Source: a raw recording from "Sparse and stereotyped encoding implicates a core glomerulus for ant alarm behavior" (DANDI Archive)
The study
The authors image odour-evoked calcium signals in the antennal lobe, the brain's first smell centre, of living clonal raider ants (Ooceraea biroi). They ask how alarm pheromones are represented across glomeruli and how alike this is between individuals.

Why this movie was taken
It is one of many recordings with alarm pheromones, general odorants or paraffin oil (negative control), collected to compare odours and ants. Here a 55-day-old worker (clonal line B; ObirOrco-QF2, 15xQUAS-GCaMP6s, ie1-DsRed) receives the general odorant isopropanol (48%) from 2.3 to 7.3 s. GCaMP6s in olfactory sensory neuron axons brightens as calcium rises. Two-photon imaging, right lobe; nominally up is lateral and right anterior, but the picture may be rotated or mirrored. Left: fluorescence, dim planes brightened. Right: rise over the first two volumes, black 0% or less, white +252%; falls are not shown. 40 volumes, about 1.2 s apart, 0 to 47.18 s; 0.385 µm per pixel. Each frame is a maximum projection of 8 of 33 planes (35-140 µm deep), so depths are merged. Sideways shifts were corrected; depth drift or remaining movement can cause speckle, patches or bright edges at right.

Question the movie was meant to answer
Does fluorescence in the antennal lobe change around the isopropanol stimulus, and if so where, when and for how long?

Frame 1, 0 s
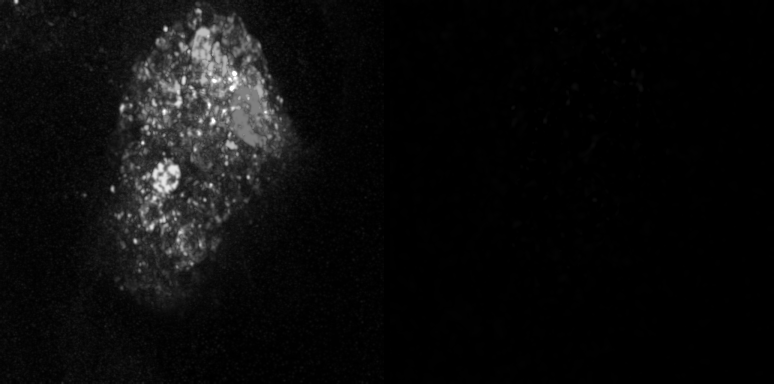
The antennal lobe of this ant is at rest, about two seconds before isopropanol arrives. Olfactory sensory neurons in the antenna send axons here, and those using the same receptor typically converge on one glomerulus, where they synapse onto projection neurons and local interneurons. Clonal raider ants have about 500 glomeruli, so the lobe is densely packed. Odorants open Orco-containing receptor channels in the antenna; spikes then travel down the axons and calcium enters their terminals, driving transmitter release. GCaMP6s reports that presynaptic calcium only in Orco-expressing neurons, so projection neurons and local interneurons stay dark.

Resting GCaMP6s already outlines the lobe as a mosaic of puncta and rounded clusters, including one compact bright cluster, probably a strongly labelled glomerulus or part of one. Resting brightness reflects indicator amount as well as calcium, so it does not mark the most active axons. The evenly bright elongated patch along one edge may be a dense axon bundle or neuropil near detector saturation, where a rise could be hidden.

The rise map is almost empty, but this volume helps define its own baseline, so that emptiness is partly built in. The test is whether isopropanol recruits a few glomeruli or many, and how long their calcium stays raised.

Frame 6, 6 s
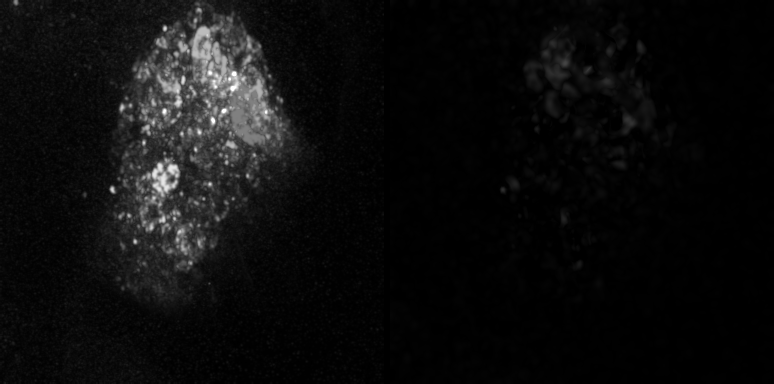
Calcium has probably begun to rise in a subset of sensory axon terminals, about 3.7 s into the isopropanol pulse. By 6 s several rounded, glomerulus-sized domains brighten together in the nominally lateral part of the lobe, while most of the opposite part stays near baseline. That grouping fits isopropanol driving several receptor types whose axons end in neighbouring glomeruli, though merged depths prevent counting them.

The order matters. Weak, scattered rises cover much of the lobe at 2 and 4 s. Because 2 s is the first volume outside the baseline and barely overlaps the pulse, that early scatter is more likely noise or slight movement than odour activity. Lateral domains start to emerge at 5 s and strengthen at 6 s. A small pair of spots at the lobe's edge has persisted since 4 s.

The compact bright cluster shows no clear rise. Its texture, and that of the elongated patch, has shifted slightly, so depth drift may contribute. Persistence or decay after odour offset will help decide.

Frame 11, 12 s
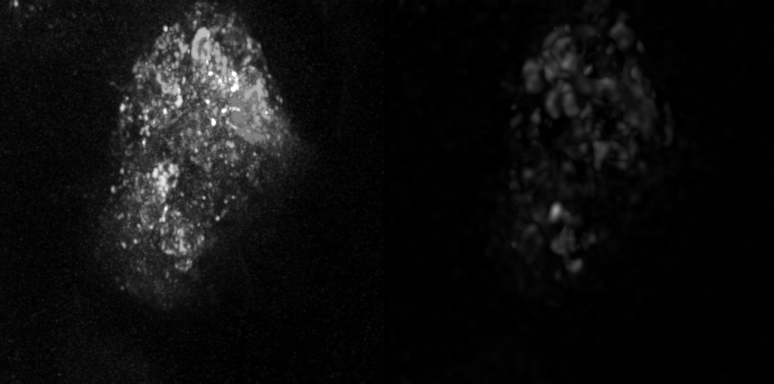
Calcium in the lateral sensory axon terminals probably keeps building through the end of the isopropanol pulse. From 6 to 8 s the same glomerulus-sized domains brighten in place while the resting texture stays largely stable, which strengthens the case for odour-driven input. More domains rise in the middle of the lobe and on the opposite side from 7 to 8 s.

After that, the rise is harder to trust. It spreads and strengthens until about 11 s, nearly 4 s after offset, and barely fades by 12 s. Lingering odour, continued firing and GCaMP6s's slow decay could all sustain the signal. However, by 11 s the compact bright cluster has lost its rounded outline and a streak has appeared beside it, just where the strongest rise lies. The tissue has probably shifted in depth, so that hotspot may be newly focused axons. The pair of edge spots has faded as well. Some lateral calcium probably outlasts the pulse, but how much is unclear.

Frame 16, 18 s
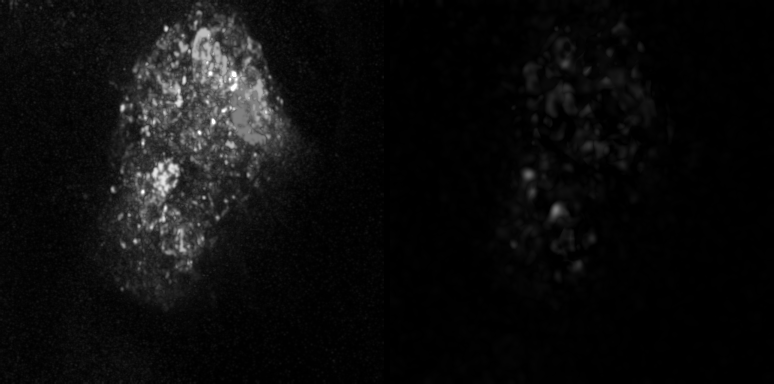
Calcium in the sensory axon terminals is now falling back toward baseline across most of the lobe. From 12 to 18 s the lateral, glomerulus-sized domains and those in the middle dim together while keeping their shapes and positions. This fits odour-evoked input winding down, with some calcium outlasting the pulse by more than 10 s. GCaMP6s unbinds calcium slowly, but usually within a few seconds, so lingering odour or continued firing probably contributes; bleaching or depth drift could also shape the decline.

The hotspot beside the compact bright cluster behaves differently, staying strong while its neighbours fade. Over the same period the cluster regains a rounder outline, so the tissue may be partly returning in depth, yet the streak under the hotspot remains. Displaced axons still explain this best, though sustained local activity is possible.

Two small spots near one edge brighten separately, at 17 and 18 s. They may be spontaneous activity or movement, and cannot be tied to isopropanol.

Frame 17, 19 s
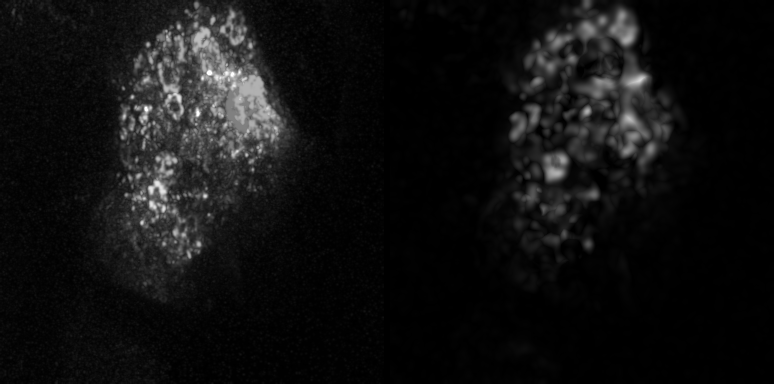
The tissue appears to have moved abruptly, bringing different parts of the antennal lobe into view, so this is probably not a second wave of sensory input. Between 18 and 19 s the resting anatomy changes along with the rise map: the compact bright cluster breaks up, the elongated patch changes outline, and ring-shaped profiles appear across the lateral and middle lobe. Calcium alone would brighten glomeruli in place, without rearranging them. The ant probably moved, perhaps through head or gut muscle contraction, shifting the brain in depth.

The rings may be glomeruli cut through their middles. In many insects, sensory axons end mainly in the glomerular rim, which would leave a dimmer core of mostly unlabelled processes.

The widespread rises, nearly 12 s after odour offset, therefore compare mismatched tissue. Any remaining isopropanol response is hidden, and calcium activity accompanying the movement cannot be excluded. The hotspot beside the cluster is lost too, but this shift cannot reveal its cause.

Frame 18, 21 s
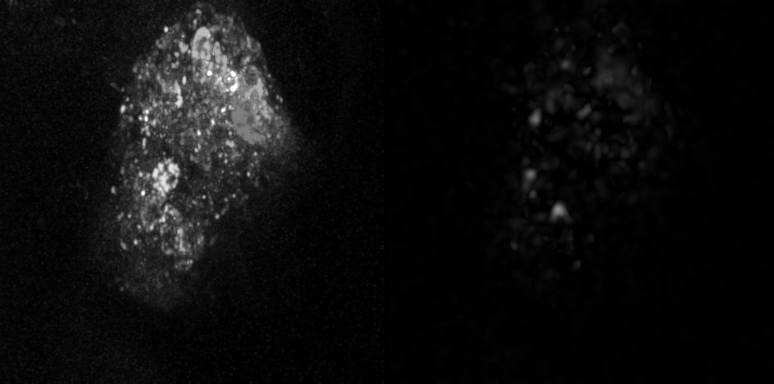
The antennal lobe has returned close to its resting position, and most sensory axon terminals now sit near baseline calcium. Within one volume, about 1.2 s, the compact bright cluster becomes round again, the ring profiles largely disappear, and the widespread rises collapse with them. That joint reversal strengthens the case that the 19 s pattern was a brief tissue displacement, such as a muscle twitch would cause, rather than a wave of activity; calcium clearance alone would not restore the anatomy.

With the tissue better matched, the isopropanol signal appears nearly over about 13 s after odour offset. The lateral and middle domains that were fading at 18 s leave only a faint, diffuse rise, perhaps residual calcium. The movement hid the end of the decay, so its exact time is uncertain.

A few compact spots remain, including an arch beside the cluster. Their small, sharp shapes more likely reflect slightly misplaced axons than sustained firing, though local activity remains possible.

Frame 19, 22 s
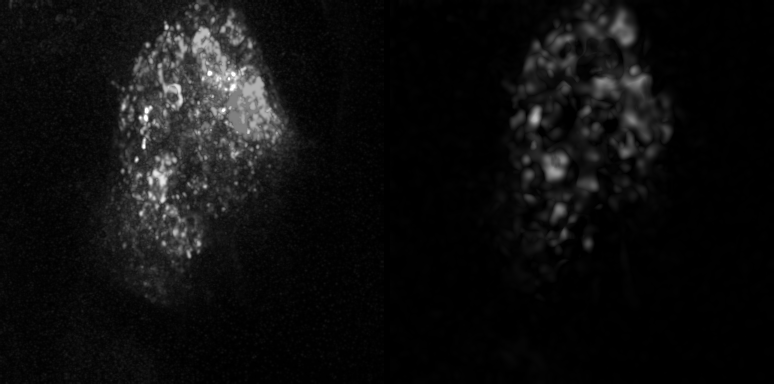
The antennal lobe has shifted again, about 2.4 s (two volumes) after the first displacement, so the renewed widespread rise is probably not a fresh wave of sensory input. Between 21 and 22 s the compact bright cluster loses its round outline, the elongated patch broadens and becomes more granular, and the rises return as irregular patches, including one over the cluster. Isopropanol ended nearly 15 s ago, and odour-evoked calcium would not rearrange the anatomy.

This shift is smaller than the one at 19 s: more of the resting anatomy survives, and the widespread rise is about a third weaker. The ring profiles of 19 s are less obvious. Instead, a hooked process and a beaded strand stand out, probably sensory axons with varicosities lying at another depth, so the lobe has moved a different distance this time. Repeated head or gut muscle contractions could do this, though two events do not establish a rhythm.

One spot near the lobe's edge persists from 21 s and lies beside the beaded strand; displaced axons or local firing could explain it. Any calcium change in this volume remains unreadable.

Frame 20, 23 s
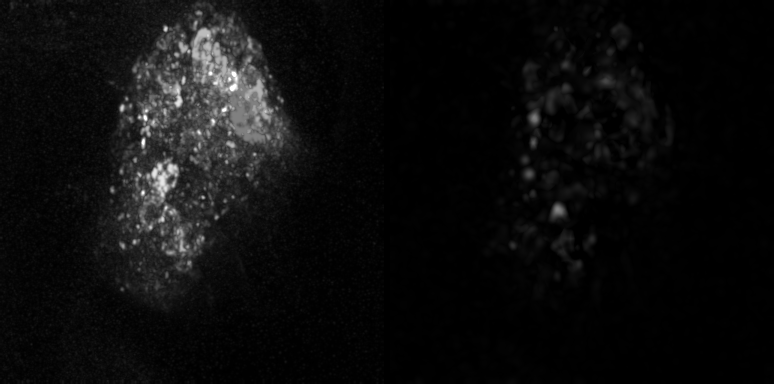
The antennal lobe has settled back close to its resting position for a second time, and most sensory axon terminals again read near baseline. Between 22 and 23 s the compact bright cluster regains its rounded outline, the hooked process disappears, and the broad patches, including the one over the cluster, collapse together. Two displacements, each largely reversed by the next volume, fit brief muscle contractions moving the brain better than repeated bursts of odour input.

About 16 s after odour offset, no clear lateral glomerular response remains, supporting the view that most isopropanol-evoked calcium has cleared.

The exceptions are small: a row of spots along the lobe's edge beside the beaded strand, and a cap-shaped spot near the cluster. The strand is still partly visible, so either it lies partly within the resting depth range, contrary to my 22 s reading, or the tissue has not fully returned. Slight misplacement probably explains these spots, but persistent calcium in a few axons remains possible.

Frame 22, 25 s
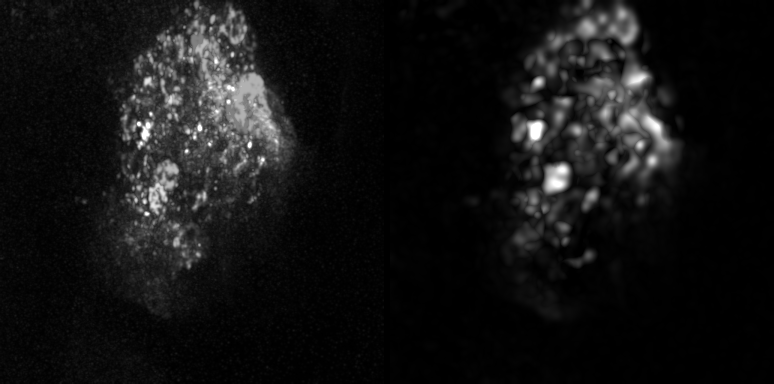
The antennal lobe has been displaced a third time, and this is its largest shift so far: the widespread rise at 25 s, averaging over 50% across the lobe, is probably mismatched tissue rather than new sensory input. The movement builds over two volumes. By 24 s the compact bright cluster has already lost its round outline, and the lobe sits much where it was at 22 s, with moderate rises to match. By 25 s the cluster separates into two lobes, the elongated patch takes on a different outline, and coarse loops of labelled axon replace the fine puncta. The strongest rises lie on the cluster's upper lobe, on beads at the opposite edge from the patch, and along the patch's outer border, where movement would bring bright axons into dim baseline positions.

The three displacements therefore begin about 2.4 s apart, but this one lasts longer and goes further. That suggests recurrent muscle contractions of varying strength, probably of the head or gut, rather than identical twitches. About 18 s after offset, any remaining isopropanol response is unreadable here.

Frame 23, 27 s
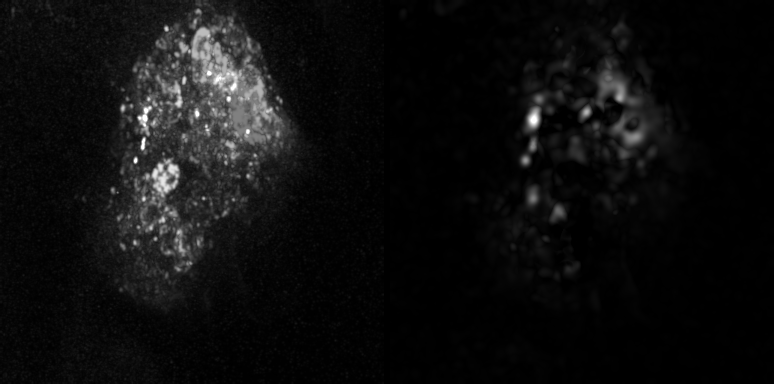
The antennal lobe has sprung back toward its resting position a third time, within about one volume, and most sensory axon terminals again read near baseline. The compact bright cluster rejoins into one round body of small clumps, and the strong rise over it vanishes. The cluster stays bright in the resting image, so that rise came from displaced tissue rather than calcium. Brief muscle contraction with elastic recoil remains the likeliest cause.

The return looks incomplete. A diffuse rise still rings the elongated patch, as expected if its border is misaligned, although saturation could hide changes in its centre. A row of spots along the opposite edge matches bright beads on the labelled strand, much like the row at 23 s. These are probably axon varicosities slightly out of place, though lasting calcium in a few axons cannot be excluded.

About 19 s after odour offset, no clear lateral glomerular pattern has reappeared, consistent with the isopropanol response having largely ended.

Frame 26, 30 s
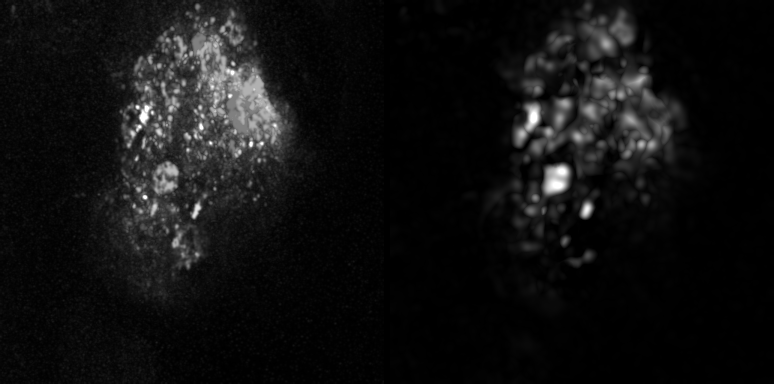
The antennal lobe settles close to its resting position, then is displaced a fourth time, so the widespread rise almost 23 s after isopropanol ended is probably not a new odour response. At 28 s, the sensory axon map is nearly quiet. The row of edge spots and the halo around the elongated patch fade there, supporting misalignment for most of those leftovers; the small spot just below the cluster persists, so lasting calcium there remains possible.

The compact cluster loses its outline at 29 s, before the large rise at 30 s, suggesting that movement began first. At 30 s the lobe's fine puncta are rearranged and a bright axon-like streak appears with its own rise. The cluster looks rounded but smoother, and carries the strongest rise. It may have moved into depths that were dim at baseline, although local calcium cannot be excluded.

The four large shifts are roughly 2.4, 3.6 and 4.8 s apart, fitting irregular muscle contractions.

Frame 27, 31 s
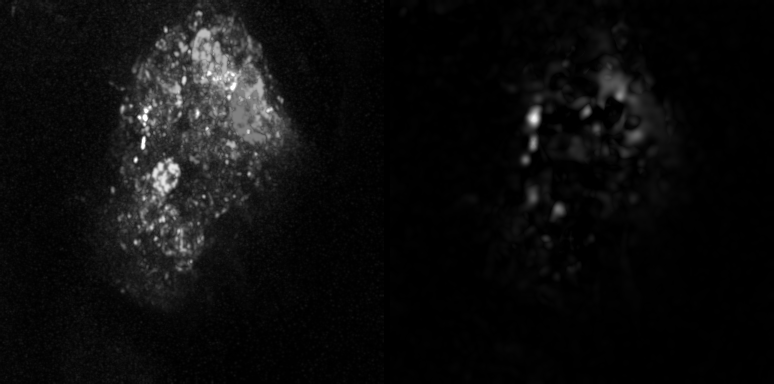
The antennal lobe has recoiled close to its resting position a fourth time, and most sensory axon terminals again read near baseline. Within one volume the compact cluster recovers its round, clumped form and loses the strong rise it carried at 30 s, while the bright axon-like streak disappears with its own rise. A near-saturating GCaMP6s signal would not usually clear completely in 1.2 s, and the anatomy would not change with it, so displaced tissue now explains that cluster rise better than local calcium.

The beaded strand behaves differently. Its main spot was already bright in the same place at 28 and 30 s and stays bright now, while the smaller spots in its row become clearer. It is also much brighter here than after the recoils at 21 and 23 s. The anatomy as a whole matches 27 s more closely than the start of the recording, so the lobe's resting position has probably crept, leaving these varicosities slightly misplaced; a gradual calcium rise in a few axons remains possible. The diffuse rise around the elongated patch fits the same creep. The spot just below the cluster is also present, so lasting calcium there remains possible.

About 24 s after odour offset, no clear lateral glomerular response remains.

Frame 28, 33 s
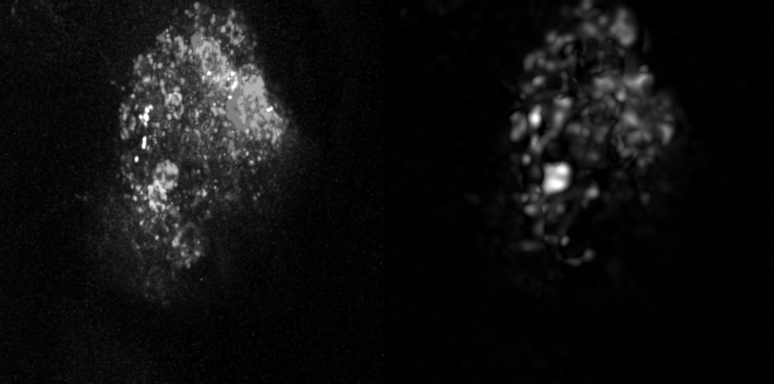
The antennal lobe has been displaced a fifth time, so the widespread rise about 25 s after isopropanol ended is probably not new sensory input. Between 31 and 33 s the compact cluster splits into an upper lobe and a lower clump, much as at 25 s, and the strongest rise covers it. Small ring profiles, perhaps glomeruli cut through their middles, appear at the lobe's edge and in its lateral part, with rises beside or over several of them. This shift follows the fourth by only about 2.4 s, so the intervals are not simply lengthening, which still fits irregular muscle contractions.

The beaded strand barely moves while the cluster is rearranged. Depths are scanned one after another, so a brief twitch may have displaced only some of them. The strand's main spot stays bright through both rest and displacement, as it did at 30 and 31 s, so its brightness does not depend on each recoil. Lasting misalignment or a calcium rise in a few axons could explain that.

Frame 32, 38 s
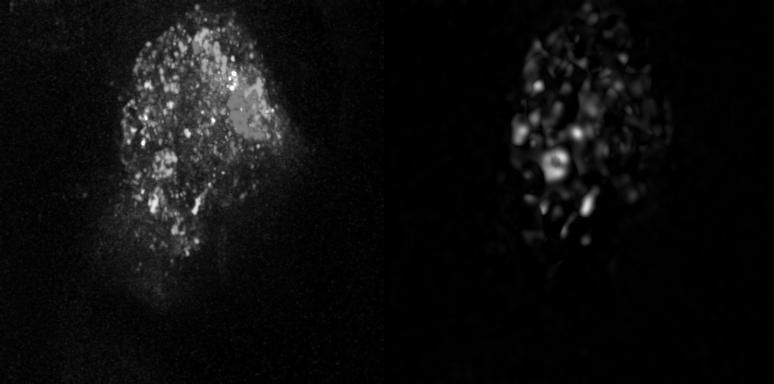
The antennal lobe no longer springs back. It stays displaced from 33 to 38 s and passes through different positions, so these shifting rises, up to about 30 s after odour offset, are probably not sensory input. At 34 and 35 s the cluster's upper lobe and its strong rise vanish, while ring profiles sharpen laterally; the arrangement at 35 s closely matches the first displacement at 19 s. At 36 s the anatomy and rise map of 33 s return closely. Those repeats suggest the brain moves back and forth along much the same path, probably in depth. A longer muscle contraction or slow sagging could hold it off rest, so the single twitch I inferred at 33 s now looks too simple.

By 38 s an axon-like streak appears with its own rise, recalling 30 s, and the rises around the elongated patch fade. The beaded strand's main spot, still strong from 34 to 36 s, dims as the anatomy changes. Its rise therefore fits misplaced axons better than lasting calcium, though local firing remains possible. No isopropanol response can be read here.

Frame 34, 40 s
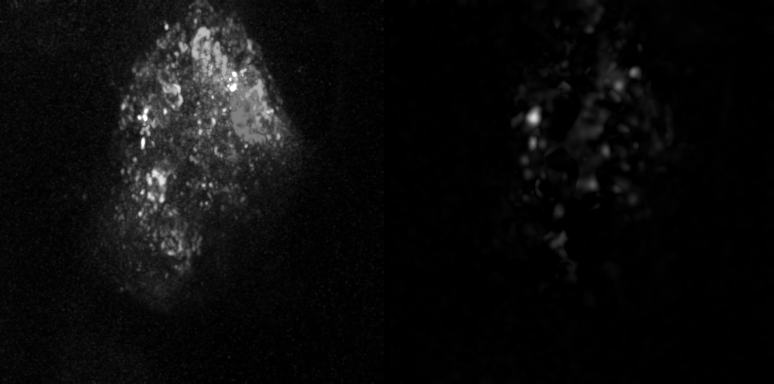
The antennal lobe recoils at 40 s after about 7 s of displacement, but only part of it comes back, and most sensory axon terminals again read near baseline. The lateral lobe and the elongated patch return close to their resting arrangement. The compact cluster and the tissue below it do not: the cluster loses its upper lobe and ring-shaped rise but forms an irregular clump rather than its round resting body, much as at 24 and 29 s. The axon-like streak is gone. A volume is scanned depth by depth, so the tissue may have been caught partway through its recoil, or some depths may still be held off rest.

At 39 s the rise beside the elongated patch has a straight border, unlike a glomerulus. The same border appears in the same place in most of the earlier displacements, including 30 and 33 s, so it probably marks where bright axons repeatedly slide over a dim baseline region.

Recoil after so long a displacement favours sustained or repeated muscle contraction over slow one-way sagging. The strand's main spot is bright at both 39 and 40 s, fitting slightly misplaced varicosities, although calcium in a few axons remains possible. Nearly 33 s after odour offset, no lateral glomerular response is evident.

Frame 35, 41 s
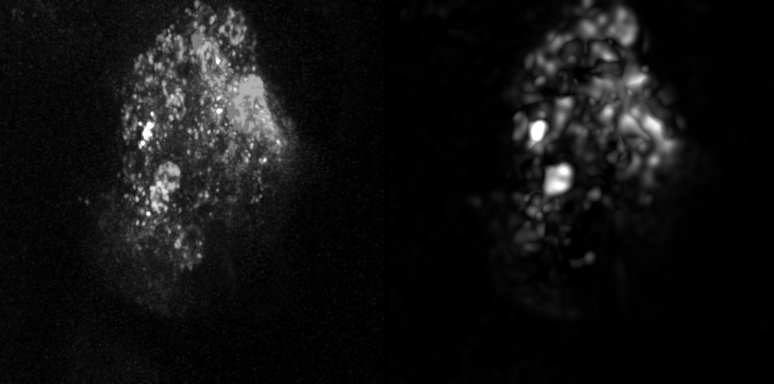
The antennal lobe has been displaced again, so the widespread rise nearly 34 s after isopropanol ended is probably not new sensory input. The recoil at 40 s, which was only partial, did not end the restless period. By 41 s the compact cluster regains the upper lobe seen at 25, 33 and 36 s, and a strong rise covers it. The elongated patch changes outline, with rises along its outer border, and a ring profile sharpens in the lateral lobe. Taken as a whole, the anatomy matches the large displacement of 25 s best, so the brain has probably moved along much the same path to about the same distance, driven by muscle contraction.

The beaded strand moves too this time. Its main bright spot shifts about 5 µm toward the cluster and its rise shifts with it, while most of the smaller spots in the row fade. The spot lay in that same position at 25 s. Calcium rising in a stationary varicosity would brighten in place, so displaced axon explains this better, although added local firing cannot be excluded.

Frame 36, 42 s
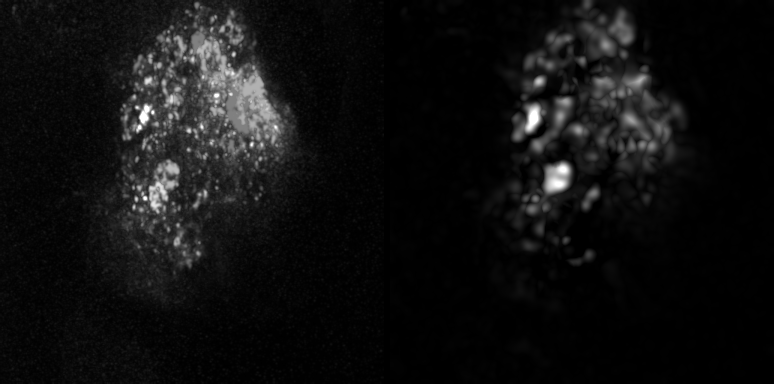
The antennal lobe stays displaced for a second volume instead of recoiling, so the rises about 35 s after isopropanol ended remain unreadable as sensory input. The compact cluster keeps its upper lobe, and the strong rise over it is almost unchanged, while tissue elsewhere rearranges. The beaded strand's main bright spot moves back away from the cluster and lengthens, with its rise following. The elongated patch broadens as the rises along its outer border fade, and the ring profile in the lateral lobe becomes less distinct.

Such uneven motion suggests that the brain is held off rest, probably by continuing muscle contraction, while some depths keep shifting or are caught at different moments of the scan. A straight row of small rises below the patch looks unlike glomeruli, but it stood in the same place at 30 and 34 s. It is therefore probably a fixed set of labelled axons or varicosities that slides into view at this displacement. The strand's rise again tracks its axon, favouring displacement over a stationary calcium signal, although added local firing remains possible.

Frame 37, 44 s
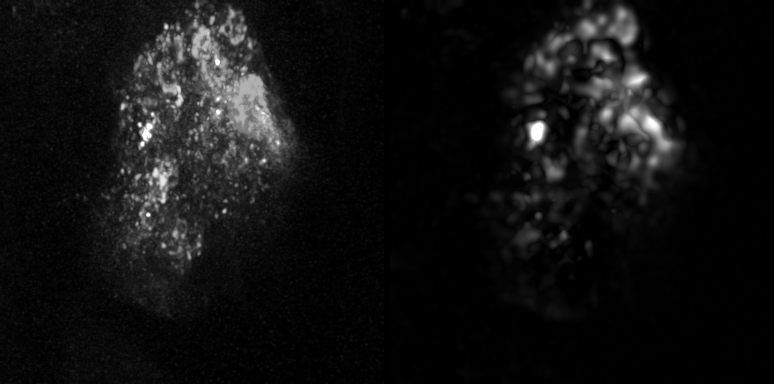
The antennal lobe remains displaced for a third volume, but different parts of it now sit at different displacements, so the rises nearly 37 s after isopropanol ended are probably still mismatched tissue. The compact cluster loses its upper lobe and loosens into puncta, and the strong rise over it shrinks to a faint remnant. Its tissue resembles the smaller displacements of 22 and 24 s, so this part has probably moved back toward rest. A hooked process, also seen at 22 s, sharpens in the lateral lobe along with ring profiles.

The elongated patch has not followed. Its outline contracts and strong rises return along its outer border, as at 41 s and 25 s, while the straight row of small rises below it disappears. The brain may be bending or rotating rather than moving as one block, or the movement may have changed direction while the depths were being scanned. Continuing muscle contraction would explain either better than a new odour response. The beaded strand's main spot shifts back toward the cluster, carrying its rise with it. Displaced axon remains the best explanation, though added local firing cannot be excluded.

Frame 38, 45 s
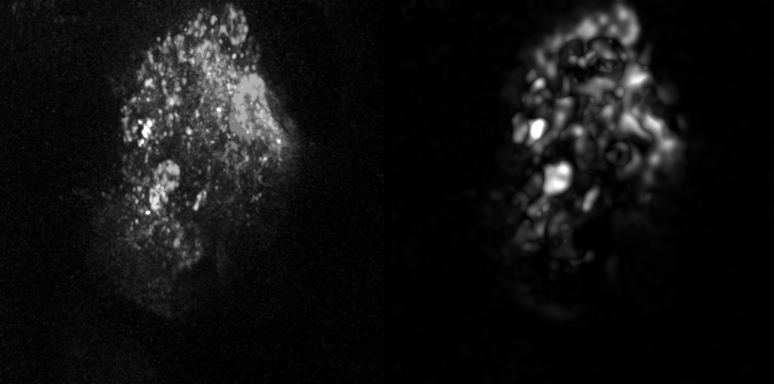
The antennal lobe remains off rest for a fourth volume and has swung back to a strongly displaced position, so the new rises nearly 38 s after isopropanol ended are probably still displaced axons. The compact cluster reassembles from loose puncta into an upper lobe and a lower clump, and the strong rise returns over the upper lobe. At the same time, the lateral hooked process and most ring profiles give way to fine puncta. A short axon-like streak also appears beside the cluster with a matching rise.

The anatomy most resembles 25 and 41 s, two of the largest displacements, and the lobe-wide rise is again among the strongest of the recording. The part of the lobe around the cluster, which had eased toward rest at 44 s, has therefore been pulled away again, which fits renewed or continuing muscle contraction rather than relaxation.

Rises along the elongated patch's outer border persist but weaken slightly, so not all of the tissue has moved equally. The beaded strand's main spot barely moves and stays strong. That fits continuing misalignment, although lasting calcium there cannot be excluded.

